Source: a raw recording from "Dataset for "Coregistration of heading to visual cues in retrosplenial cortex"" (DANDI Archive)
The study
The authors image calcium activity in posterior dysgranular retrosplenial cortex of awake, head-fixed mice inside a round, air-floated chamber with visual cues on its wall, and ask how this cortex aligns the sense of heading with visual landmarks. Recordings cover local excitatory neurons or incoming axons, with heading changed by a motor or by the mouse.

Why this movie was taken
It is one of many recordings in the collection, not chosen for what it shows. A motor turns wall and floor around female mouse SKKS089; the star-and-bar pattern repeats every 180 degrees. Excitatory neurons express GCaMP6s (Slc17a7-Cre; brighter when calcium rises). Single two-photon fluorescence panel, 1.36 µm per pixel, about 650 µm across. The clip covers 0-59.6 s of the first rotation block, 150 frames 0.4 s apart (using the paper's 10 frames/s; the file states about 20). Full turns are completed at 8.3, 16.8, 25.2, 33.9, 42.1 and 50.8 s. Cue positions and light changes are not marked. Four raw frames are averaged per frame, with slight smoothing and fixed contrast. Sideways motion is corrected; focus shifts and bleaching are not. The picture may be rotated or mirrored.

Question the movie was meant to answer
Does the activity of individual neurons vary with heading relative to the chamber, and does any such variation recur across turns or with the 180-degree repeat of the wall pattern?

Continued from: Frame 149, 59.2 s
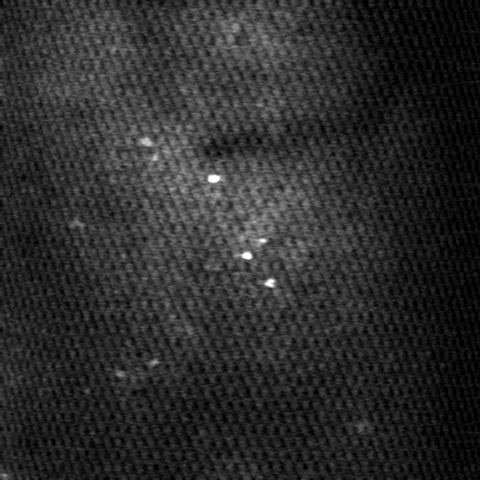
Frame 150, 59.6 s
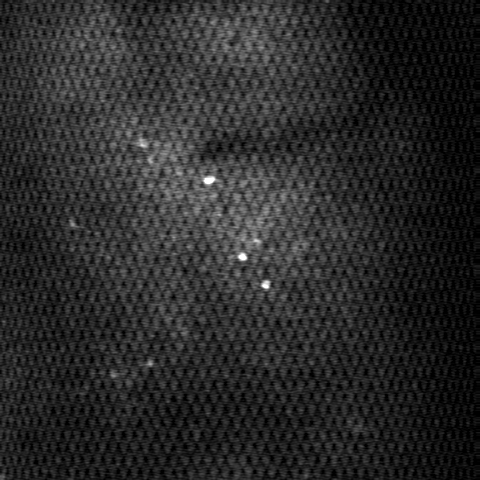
The brightest excitatory neurons keep their calcium high as turn seven ends, which the recorded heading puts at about 59.6 s. The soma just below the vessel shadow, the lower neuron of the deeper pair and the one beyond it stay near display maximum, as expected if they are still firing or GCaMP6s has not yet released its calcium. The fainter somata, including the pair's upper neuron and the two off the shadow's tip, all dim. Every traceable soma also moves about 6 µm the same way in this 0.4 s, so tissue movement not fully corrected, with some focus change, explains the shared dimming better than several cells falling silent together.

Across the clip, individual neurons do vary, and some probably fire real bursts. A late-turn rise below the shadow in several turns hints at once-per-turn activity, but it missed turn six and the cell was bright through most of turns one and two. A deep soma lit near several turn boundaries is a second hint, also with missed turns. No 180-degree repeat recurs reliably. With movement and unmarked cue positions, heading tuning remains unproven.

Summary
Retrosplenial excitatory neurons are thought to combine visual landmarks with heading signals (PMC6055052). Spiking lets calcium into the soma, where GCaMP6s brightens quickly and dims over a second or more. Here the chamber turned while the head stayed still, so visual input could change without vestibular turning signals.

A small, scattered set of somata was bright at any time, and its membership kept changing. Several cells faded by 4.8 s at a pace that fits falling calcium, in a stable plane. From about 8 s the neuropil texture drifted away from its opening pattern, so the cell-by-cell turnover through 16.8 s mixes firing with focus. Many somata appeared around 18-18.8 s, a group collapsed within 0.4 s at 19.6 s, and by about 24 s the plane had swung back, relighting several opening sites. It was steadiest from 24 to 30 s. One neuron stayed bright from 23.6 to about 46 s. Later, probable bursts (near 41, 52 and 54 s) mixed with shared dimming and exchanges between neighbours.

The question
Partly. Individual neurons did vary during rotation, but the movie does not establish that heading caused it. The soma just below the vessel shadow brightened late in turns three, four, five and seven (near 24, 32.8, 41.2 and 58 s). But it stayed dark near 49.5 s in turn six, brightened mid-turn near 37 s, and was bright through most of turns one and two. Over the whole clip its signal followed the turn rate no better than many arbitrary rates. A deep soma lit near 0, 6-7, 24.4, 33, 42.5 and 59 s followed the turn rate better than any arbitrary rate tried. It was absent at the ends of turns two and six, however, and was picked from 28 sites, so it remains a candidate. The isolated deep soma near it also brightened late in several turns, but peaked mid-turn near 37 s and tracked the shifting neuropil texture, so focus explains it better. No traceable neuron reliably repeated after half a turn; the 4 s exchange at 36.8-40.8 s is probably plane wobble.

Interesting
1. The persistent neuron outlasted two and a half turns (23.6-46 s). It might carry a steady state signal, such as arousal, or have slow or saturated indicator. I am fairly sure of the long signal, but not its cause. Unclipped traces from stationary and rotating periods, with pupil and running records, would help.

2. Two neurons about 26 µm apart differed in dominance: the upper was brightest at 0 s and near 52 s, the lower, at the persistent cell's site, at 59.6 s. Competing inputs or inhibition could do this, but both were bright together near 37 s, and focus change is at least as likely. Volumetric imaging with a structural marker would separate these; silencing interneurons would then test inhibition.

3. Many somata brightened together near 18 s, about 10 s into a drift of the plane. Axial shifts of several microns are known in awake mice (PMC7318612). A movement or startle could both excite the network and displace the brain. I am fairly sure of the displacement and unsure of the shared firing. Body video with depth-tracked imaging, or simultaneous electrophysiology, could test it.

